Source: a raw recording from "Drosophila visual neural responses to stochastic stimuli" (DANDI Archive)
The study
The authors altered ion channel expression in single cell types of the fruit fly motion-detection circuit to ask how the timing of excitatory and inhibitory inputs sets the speed tuning of the direction-selective T4 (light edges) and T5 (dark edges) neurons. Mi1 is one of the excitatory inputs to T4.

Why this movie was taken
It is one of many recordings across genotypes. By its label it is a genetic control: Mi1 driver, no manipulation. A living female fly's optic lobe was imaged by two-photon microscopy (930 nm excitation); T4 and T5 carry GCaMP6f, which brightens as calcium rises. Left: fluorescence, fixed contrast. Right: dF/F against each pixel's 25th percentile in this clip, from -100% (black) to +509.8% (white), dim pixels damped. The session included random gratings, but what was shown during this clip is not stored. Only the first 780 of 12762 raw frames are used, 4 averaged per movie frame, about 0.31 s each at the stated 13 Hz (the series header's 3 Hz is taken to be an error), covering 0 to 59.69 s. Smoothing is 1 px; scale unknown. Stored frames appear already motion-corrected; 161 raw frames shifted by over 8 px were moved back, so black margins and jumps can be artefacts. Horizontal stripes or uniform flicker are probably stray stimulus light. The picture may be rotated or mirrored.

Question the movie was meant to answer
Does T4/T5 calcium fluorescence change during the session in a control fly and, if so, where and when?

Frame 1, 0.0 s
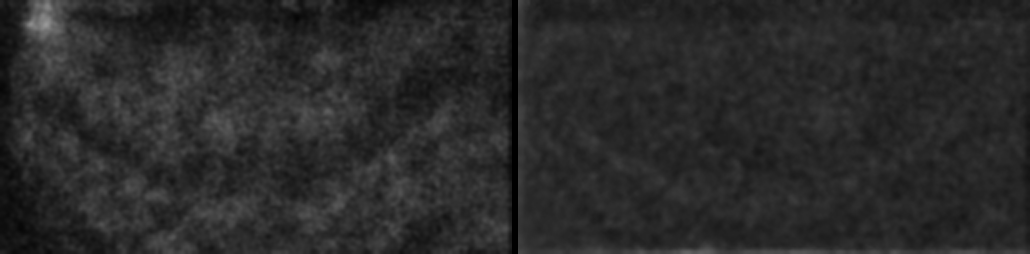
T4 and T5 are the first strongly direction-selective neurons in the fly's motion pathway, and here their GCaMP6f reports calcium in their neurites. From other work, T4 dendrites in medulla layer 10 compare inputs from neighbouring points in space: fast excitation from Mi1 and Tm3, flanked by differently timed inputs such as Mi9, Mi4 and C3. T5 does the equivalent for dark edges in the lobula. Both send axons to the lobula plate, where four layers each carry one preferred direction. Motion in that direction depolarises the cells, opens voltage-gated calcium channels and should brighten the indicator.

The study changes ion channels in single input types to see whether their timing sets speed tuning. This fly carries the Mi1 driver without a manipulation, so it shows the unaltered circuit.

The population is now near its resting calcium level: the dF/F map is almost uniformly at the grey that marks zero, with no focal responses, and the bright lower rim is probably a registration edge. Basal fluorescence outlines a broad central neuropil region, separated by a darker curved gap from an outer band. These are probably T4/T5 arbor layers, but I cannot assign them confidently. The brightest patch, at one corner, could be densely packed neurites or somata; brightness alone does not show activity.

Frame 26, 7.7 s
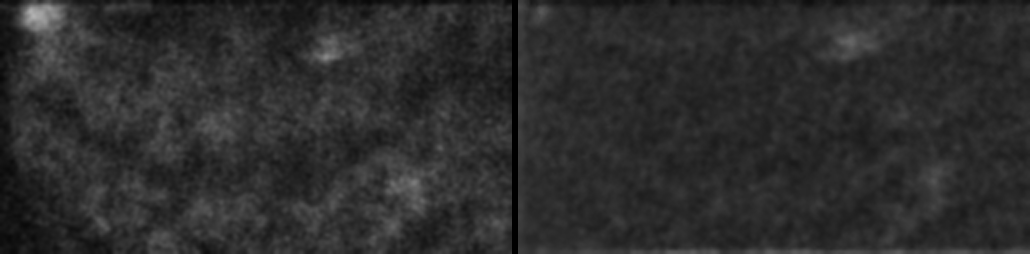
Small groups of T4/T5 neurites are now producing brief, local calcium rises while most of the population stays near baseline. At 1.8 s a thin strip along the inner margin of the outer band brightens together with a clump at its end, and by 2.5 s activity has shifted to neurites on the bright-corner side of the central neuropil and patches of the adjoining band; all are near baseline by 3.7 s. A clump in the middle of the outer band rises from 4.3 s, peaks at 4.6 s at nearly twice its baseline and has faded by 5.8 s, with a faint column above it in the neuropil. From 7.1 s a compact focus at the far margin of the central neuropil rises, reaching roughly twice its baseline by 7.7 s, when a fainter one appears in the outer band.

The changing locations argue against uniform stray light. They fit retinotopic cells, each driven briefly when suitable motion crosses its own small receptive field, with calcium cleared and GCaMP6f dimming within about a second. The paired sites may be different arbors of the same columns, or separate T4 and T5 groups. Without the stimulus record, spontaneous activity remains possible, and the slight change at the bright corner could be tissue movement.

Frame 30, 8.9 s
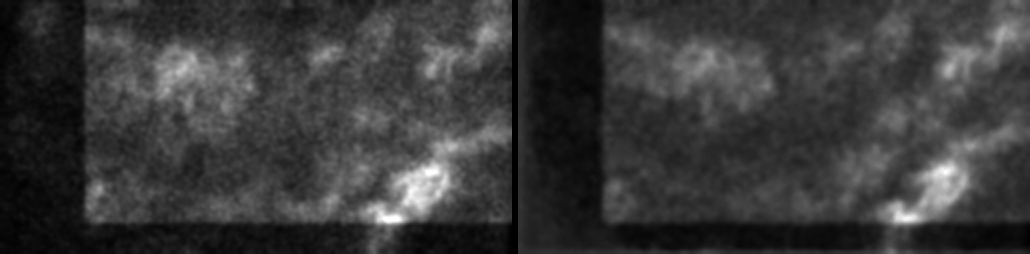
A much larger T4/T5 population is now active, and its calcium stays high for about a second rather than flickering. The faint outer-band focus at 7.7 s was probably the start: by 8.0 s that site and a neighbouring one have brightened steeply, the neighbour to more than four times its baseline, and the facing edge of the central neuropil is already joining. By 8.6 s activity extends along the band and into a second, roughly parallel strip. A broad, weaker patch in the opposite half of the neuropil appears at 8.6 s and strengthens by 8.9 s.

This staggered recruitment fits strong, lasting motion input reaching different retinotopic groups, or layers with different preferred directions, in turn. Three other control flies from the same dataset also become active within about two seconds of this moment, so a shared visual stimulus is a likelier cause than this fly's own state or spontaneous firing, although the stimulus itself is not recorded.

The rise precedes the frame shift at 8.9 s, so displacement did not cause it. The black margins, the lost bright corner and the apparent fusion of the two patches are probably registration effects.

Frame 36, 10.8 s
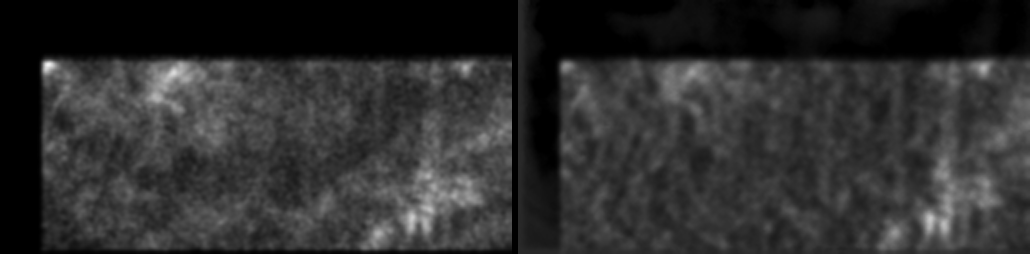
The T4/T5 groups recruited at 8 s are now losing calcium again over about two seconds, as expected when their input weakens, the neurites repolarise and calcium is cleared. The second outer-band site falls from about three and a half times its baseline at 8.6 s to about two and a half times at 9.8 s and under twice by 10.8 s. Activity reaches farther along the band as it fades: between 8.9 and 9.8 s the compact clump becomes a continuous strip. The broad patch in the opposite half of the neuropil narrows to a small focus, partly because the dark margin now covers its upper part, and all three regions are dim by 10.8 s.

The registration offset swings from one side to the other during this time, but the resting texture of quiet neuropil still matches its usual pattern once a small residual shift is allowed for. The imaging plane has therefore probably not changed, and the fading is likely to be real. The fine, fibre-like texture and the breaking of the strip into finger-like pieces from 10.2 s are better explained by that residual misalignment than by new neurites entering focus. Exact sizes remain uncertain for the same reason.

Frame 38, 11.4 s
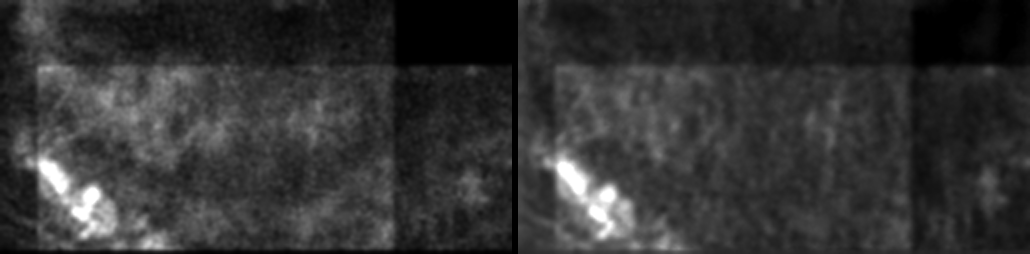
A new group of T4/T5 neurites, at the opposite end of the field from the earlier outer-band sites, is probably undergoing a strong calcium rise. Nothing stands out there at 10.8 s. At 11.1 s one compact focus is near the top of the dF/F scale, with a thin, weaker strip leading to a second. By 11.4 s the strip holds several very bright clumps, one set slightly to its side.

The onset at 11.1 s comes while alignment and the nearby neuropil pattern are largely unchanged, which favours activity over sideways displacement; movement in depth remains possible. Beaded clumps along a narrow strip would fit neighbouring columns' arbors in one layer, driven by motion in another part of the visual field, but I cannot identify the layer.

The earlier outer-band sites are still active at 11.1 s. Their fading at 11.4 s cannot be read as calcium decay, because that frame averages differently shifted raw frames, diluting signal at the margins and possibly clipping the strip's end.

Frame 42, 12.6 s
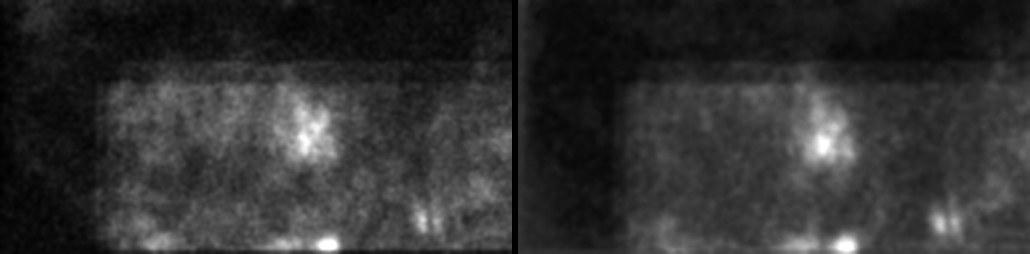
T4/T5 activity is now travelling through the optic lobe: successive neurite groups brighten and dim in order, in two regions at once. At 11.7 s the strip's first clumps are dimming while clumps nearer its other end are very bright. By 12.3 s the whole strip is much weaker, and by 12.6 s a compact focus shines farther along the field edge. In the central neuropil a faint patch at 11.7 s strengthens at 12.0 s, spreads the same way at 12.3 s, and gives way to a strong focus beyond it at 12.6 s.

The strip keeps its place and outline as it fades through 12.3 s, so its dimming is probably real calcium decay, which strengthens the activity reading at 11.1 s. Its absence at 12.6 s is uninterpretable under the dark margin.

Parallel advance fits an edge or bar crossing the visual field, driving matching retinotopic positions in two arbor layers. Without the stimulus record this remains inference, and tilting tissue could contribute, especially at 12.6 s.

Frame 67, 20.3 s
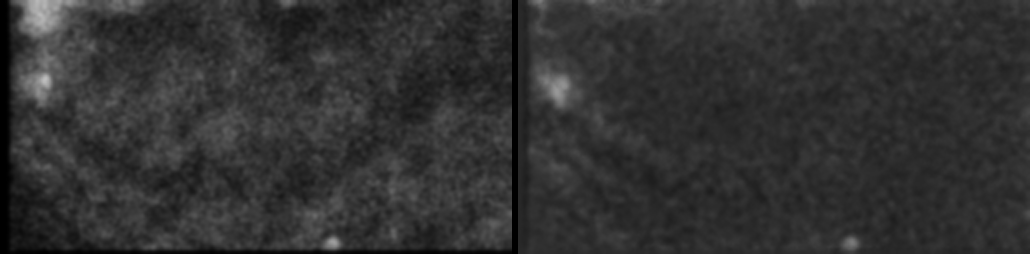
T4/T5 activity first finishes crossing to the far side, and the population then returns to near-resting calcium with only local responses. The central-neuropil focus of 12.6 s gives way to neurites just beyond it by 13.2 s and fades in place to near baseline by about 14.5 s, while outer-band clumps on the same side light at 12.9 to 13.5 s. This extends the parallel advance seen up to 12.6 s. A broader far-side patch of the band stays elevated from 14.5 to 15.7 s.

Two small groups respond afterwards. At 18.2 to 18.8 s a compact, branched group at the lower margin of the central neuropil rises to about twice its baseline and fades. One outer-band group, below the bright corner, is elevated with neighbouring neurites at 16.6 s, near baseline at 17.8 s, then bright from 19.1 s and still bright at 20.3 s while most of the rest is quiet. Such confined activity fits a few retinotopic columns being driven again, perhaps by a recurring or lingering local stimulus; spontaneous activity is possible. The mottled dF/F at 13.8, 15.1 and 19.1 s is probably misalignment.

The corner patch has returned with little dF/F signal, so it mainly reflects high basal fluorescence. The compact focus at the field edge outlasts the sweep, dimmer and fluctuating through 20.3 s, so it may be a separate, persistently bright structure.

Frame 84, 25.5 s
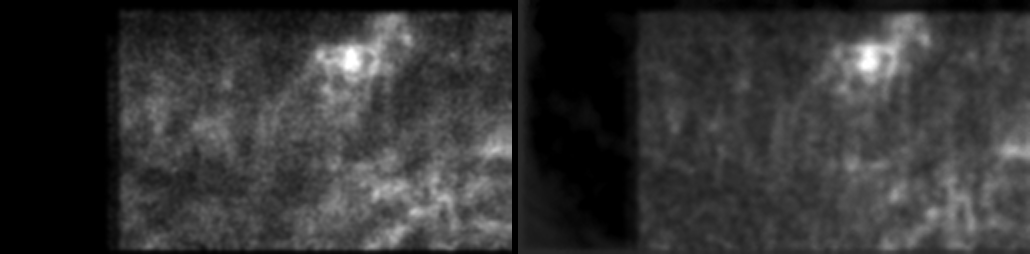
T4/T5 activity now sweeps away from the bright corner along both arbor regions, after a separate far-side response. The outer-band group below the bright corner stays bright through 22.2 s, then dims by 22.8 s as a mesh of neurites on the far side rises steeply from a faint signal at 22.2 s and weakens again by 23.4 s. At 23.4 s, with the brain well aligned, outer-band arbors nearest the corner brighten; the beaded stretch nears the top of the dF/F scale at 23.7 s, and its brightest part moves along the band through 24.0 and 24.3 s. The central neuropil advances the same way: its corner side is active at 24.0 s, its middle at 24.6 to 24.9 s, and a strong focus near its far upper margin at 25.5 s, a crossing of about 1.5 s. Earlier groups dim behind each front.

Columns driven in turn by an edge or bar crossing the visual field would explain this order, with matching retinotopic positions in two layers or in dendrites and axons. The aligned frames from 24.3 to 24.9 s carry the sequence, and at 25.5 s the resting texture still matches despite the large offset, so tissue movement is an unlikely cause. The direction and speed resemble the advance at 11 to 13.2 s, and similar sites are lit about 12.5 s apart, which suggests a recurring stimulus.

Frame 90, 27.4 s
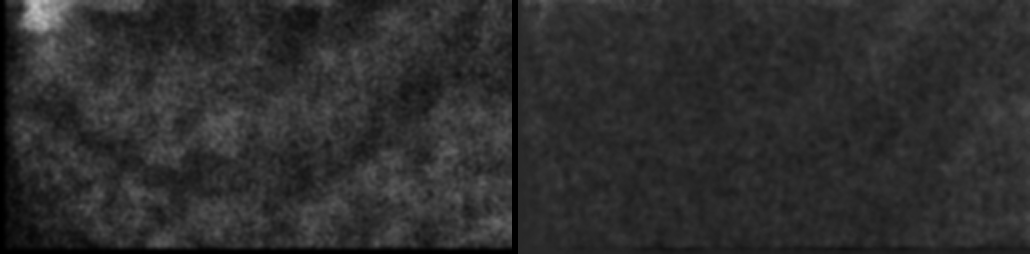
T4/T5 calcium returns to rest almost everywhere within about two seconds, but not in step. The central-neuropil focus bright at 25.5 s is already weakening at 25.8 s, while branched neurites in the facing outer band brighten, peaking around 25.8 to 26.2 s. A second far-side patch also stands out at 26.2 s. All fade steeply by 26.5 s, leave only traces at 26.8 s, and are gone in the nearly uniform dF/F map at 27.4 s.

Much of this decline precedes realignment at 27.1 s, the focus and a faint neuropil patch keep their positions, and the resting texture is unchanged. Repolarisation and calcium clearance are therefore the likely cause.

The offset between groups fits motion input leaving one retinotopic group or layer before another, with the far-side arbors last because the sweep ended there. Three other control flies also fall quiet between about 25.5 and 26.5 s, so the end of a shared stimulus is a likelier cause than a change in this fly's own movement or arousal.

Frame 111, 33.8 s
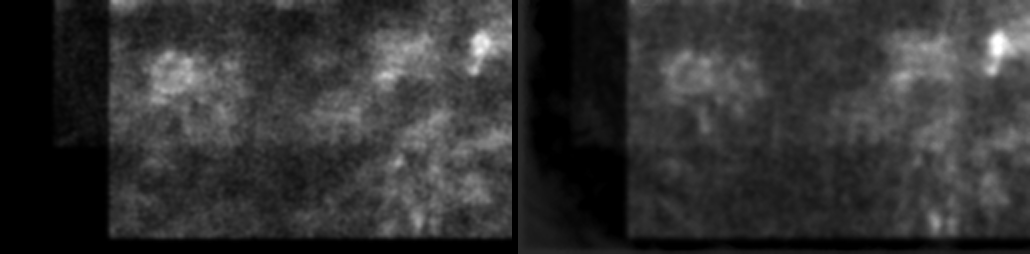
T4/T5 neurites respond again in small groups that hand over from site to site, and the brain stays aligned through 33.2 s, so these are probably real calcium signals. At 28.3 s weak foci appear in the central neuropil near the bright corner and in the outer band at the far side. The near-corner group peaks at 28.9 s at about twice its baseline; at 29.5 s it is dimmer while adjacent band neurites join, and it rises again at 29.8 s. By 30.8 s activity occupies a round patch and a strip along the neuropil's lower edge. At 31.7 s the patch persists as a ring while the strip's far end is quiet. At 32.6 s both fade as neurites across the neuropil brighten, and by 33.2 s the response has moved toward the far side.

The strip's retreat argues against one edge sweeping steadily across; changing local motion, as in random gratings, fits better, though spontaneous activity is possible.

At 33.8 s the ring site is bright again and a distant focus nears the top of the scale. The brain is displaced there, but the resting texture still matches, and three other control flies also become strongly active within about a second of this time. A shared stimulus is therefore the likeliest cause of this new, stronger bout.

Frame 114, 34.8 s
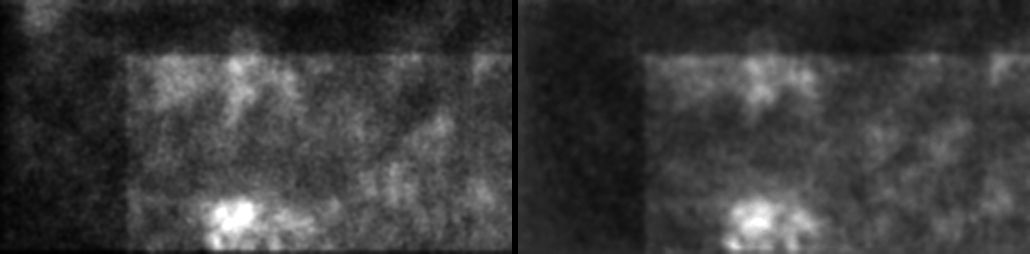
T4/T5 activity is now travelling along the tissue in two roughly parallel regions, from the side of the distant focus toward the ring site. In the lower strip, a focus that stands out at 34.2 s gives way to a broader clump farther along at 34.5 s, then to one near the top of the dF/F scale at 34.8 s. In the neuropil above, the patch lit at 33.8 s shifts and peaks at 34.2 s, fades by 34.5 s, and neurites beside the ring brighten by 34.8 s.

The ring and the distant focus keep their positions while the active sites advance, so sideways displacement cannot explain the sequence; movement in depth still could contribute.

Successive columns depolarising as an edge crosses the visual field would fit, with matching retinotopic positions probably driven in both regions. The advance runs toward the bright-corner side, opposite to those at 11 to 13 s and 24 to 25.5 s, which would fit motion in the reverse direction through the same map. The argument against a steady sweep made for the weaker activity before 33.8 s does not extend to this episode. Fading of the ring and distant focus is uncertain because the margin clips both.

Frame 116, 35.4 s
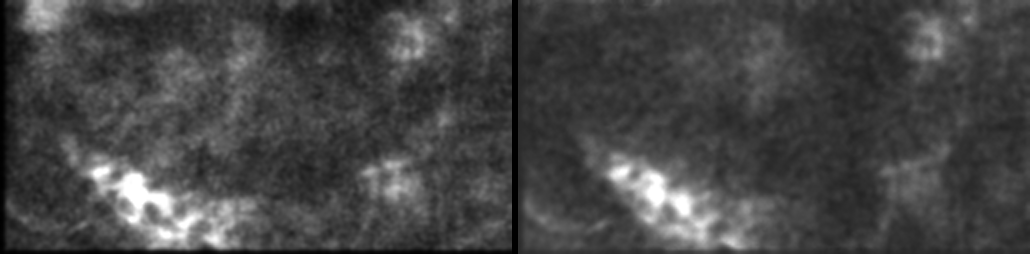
T4/T5 calcium is now concentrated in the lower strip, where activity spreads along neighbouring arbors toward the bright-corner side. The clump near the top of the dF/F scale at 34.8 s is joined by a previously quiet stretch at 35.1 s. By 35.4 s the brightest sites lie farther along, in a mesh of beads around dark gaps, and the starting end is much weaker. Columns depolarising in turn as motion crosses the visual field would explain this. The far end was under the margin at 34.8 s, so its onset cannot be timed.

The neuropil above does not keep pace: its patch holds its position and fades by 35.4 s. This suggests clearance of calcium after input ends, and limits the parallel advance inferred at 34.8 s.

The brain is realigning, yet several features hold their place and the resting texture at 35.4 s is the usual one, favouring real activity. The thin fibres that appear near the strip are therefore probably active connecting neurites rather than a new focal plane. A ring-shaped group on the far side strengthens between 35.1 and 35.4 s, so recruitment extends beyond the strip.

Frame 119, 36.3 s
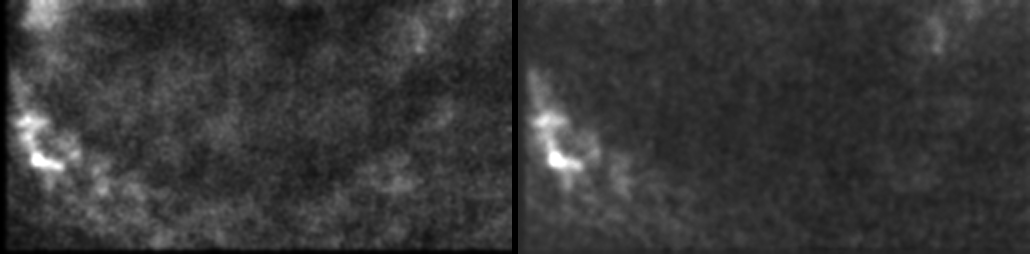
A wave of T4/T5 activity is finishing its run along the lower strip, reaching the field edge below the bright corner. The leading arbors brighten in turn: two clumps beyond the 35.4 s peak are near the top of the dF/F scale at 35.7 s, a patch farther along joins at 36.0 s, and a compact focus there rises steeply at 36.3 s. Behind them, each clump dims in place within about 0.3 to 0.6 s, consistent with repolarisation, calcium clearance and GCaMP6f decay.

The bright corner and far-side groups stay in register, so this is a handover between neighbouring arbors, not sliding tissue. It strengthens the 35.4 s reading: columns are probably driven in sequence as an edge crosses their receptive fields.

The far-side groups fade without a comparable advance, so the sweep belongs to the strip. Its end lies near the group active repeatedly at 16 to 22 s, possibly the same arbors. Whether it continues past the field edge cannot be seen.

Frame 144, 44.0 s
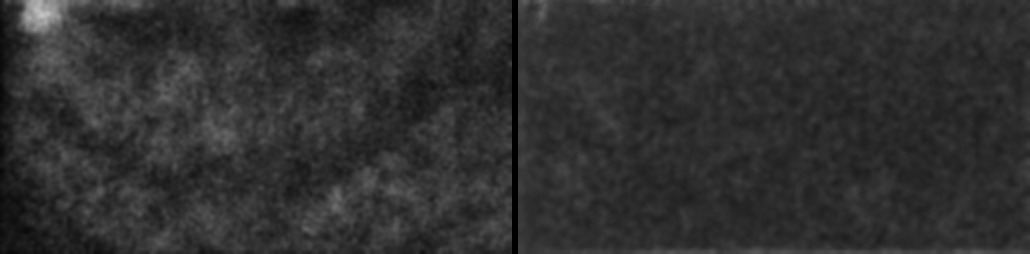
T4/T5 activity has switched from the lower strip to the far side of the field, then contracted to one small group that stays active for several seconds. By 37.5 s the strip's end is much weaker, while neurites in a broad column from the upper far side down to the outer band are strongly elevated. Arbors at the column's inner lower edge rise from 37.2 s and peak at 37.8 to 38.2 s, reaching the top of the dF/F scale as a mesh around a dark gap. By 38.8 s most of the column above has dimmed, and the mesh is falling too, but slowly: it keeps its outline and about 40% of its peak at 41.5 s, weakens by 42.8 s and is gone by 44.0 s.

The strip's clumps halved within about half a second, so this group was probably driven continuously or repeatedly, perhaps by local motion lingering in a few columns' receptive fields; slower calcium clearance and spontaneous activity are possible. Its final fading fits calcium clearance once input ends.

The bright corner stays in place throughout, so strong activity does not require brain displacement. The population is now near rest.

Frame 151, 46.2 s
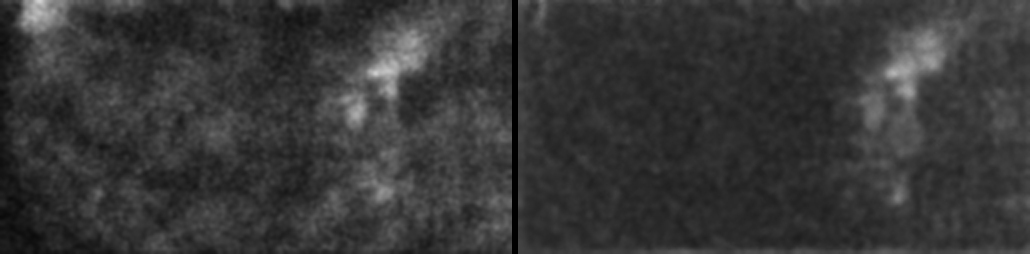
The T4/T5 population stays near rest for almost two seconds, then one large group on the far side activates abruptly. Until 45.8 s only small outer-band foci respond: one appears faintly at 44.6 s, strengthens at 44.9 s and weakens by 45.5 s, when a thin strip lights beside it; two weak foci remain at 45.8 s. A faint haze at the upper far side is then the only hint of what follows. By 46.2 s a clumped, branching group there has risen to perhaps three to four times its baseline, with weaker signal reaching down to a separate outer-band focus.

The bright corner holds its place and the opposite half stays quiet, so sideways displacement is unlikely; movement in depth remains possible. Near-simultaneous depolarisation of neighbouring columns by newly arriving motion would fit. The active group follows the darker gap between arbor regions, so connecting neurites may contribute. The territory resembles the column active at 37.5 s, suggesting repeated recruitment.

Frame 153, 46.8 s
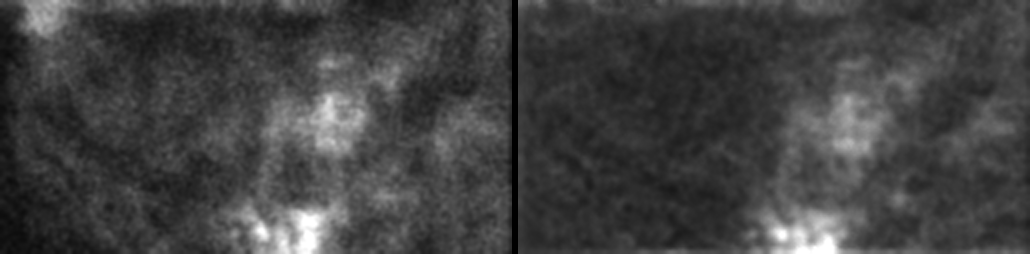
T4/T5 activity is moving inward from the upper far side, as one arbor group hands over to the next within about 0.6 s. At 46.5 s the branching group beside the dark gap is already weaker, while neurites just inside it brighten into a ring around a darker core, with a short strip below. By 46.8 s the first group has largely faded, the ring is dimmer and broader, and a clump in the lower strip is near the top of the dF/F scale, with faint neurites linking the two regions.

An edge crossing neighbouring receptive fields would fit, with earlier columns repolarising and clearing calcium. The margin hides most of the lower strip at 46.5 s, so its onset cannot be timed, and it may be a separate arbor layer driven in parallel.

The outer-band focus keeps its place throughout and the bright corner is back by 46.8 s, so sliding tissue cannot explain the handover. The ring's softer outline may reflect slight movement in depth. My 46.2 s reading of near-simultaneous depolarisation now looks like the start of a sequence.

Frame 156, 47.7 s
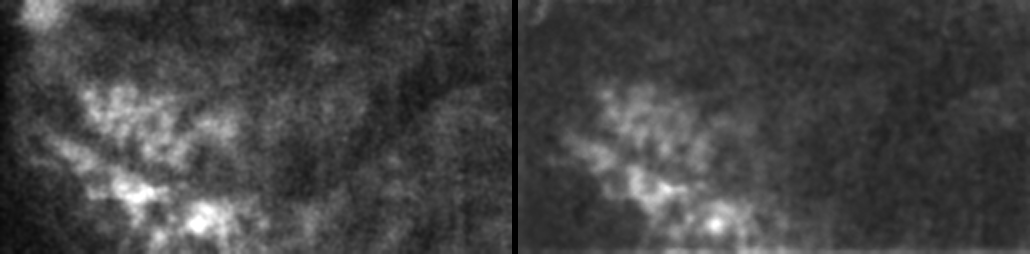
T4/T5 activity is sweeping toward the bright-corner side along two neighbouring arbor regions at once, as successive neurite groups take over from one another. In the central neuropil, the ring gives way to a patch just inside it at 47.1 s, a branched group farther along at 47.4 s and a broad mesh at 47.7 s. The lower strip keeps pace: one clump reaches the top of the dF/F scale at 47.4 s, then dims in place as arbors ahead of it brighten along the neuropil's curved margin. Behind both fronts, calcium falls toward baseline within about 0.3 to 0.6 s.

The bright corner barely moves, so sliding tissue cannot explain this advance. An edge or grating bar crossing the visual field would fit, driving matching retinotopic columns in two layers that remain separated by a darker gap. They could be different T4/T5 layers, or dendritic and axonal arbors.

This is the clearest parallel advance so far and supports the separate-layer option raised at 46.8 s.

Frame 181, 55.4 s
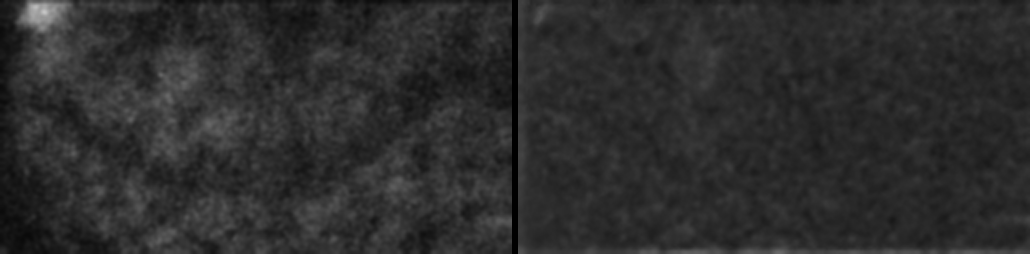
The double sweep has reached the bright-corner side and ended, T4/T5 activity has passed to the far side, and the population has now returned to rest. Both fronts arrive near the corner at 48.0 to 48.3 s. By 48.9 s the central-neuropil mesh has shrunk to a forked remnant and only one lower-strip clump stays clearly bright, so most columns there have probably repolarised and cleared calcium. Far-side arbors rise from 49.2 s, and at 50.2 s a ring beside the dark gap, an oblique band running to the upper far side and branched outer-band neurites are elevated. A thin process joins the ring to the outer band, making the connecting neurites suggested at 46.2 s more plausible.

The ring outlasts the outer-band signal, is still visible at 51.7 s at about half its peak, and is almost gone at 52.9 s, suggesting continued or repeated input. The bright corner largely holds its place, so sliding tissue is unlikely. Only a faint, brief neuropil patch at 54.8 s interrupts the quiet.

This repeats the order seen from 35 to 44 s: strip, far-side column, lingering group, rest. Strong bouts recur about every 12.3 s, and three other control flies have bouts at similar times, so a recurring stimulus sequence is likely and an internal rhythm or chance much less so.

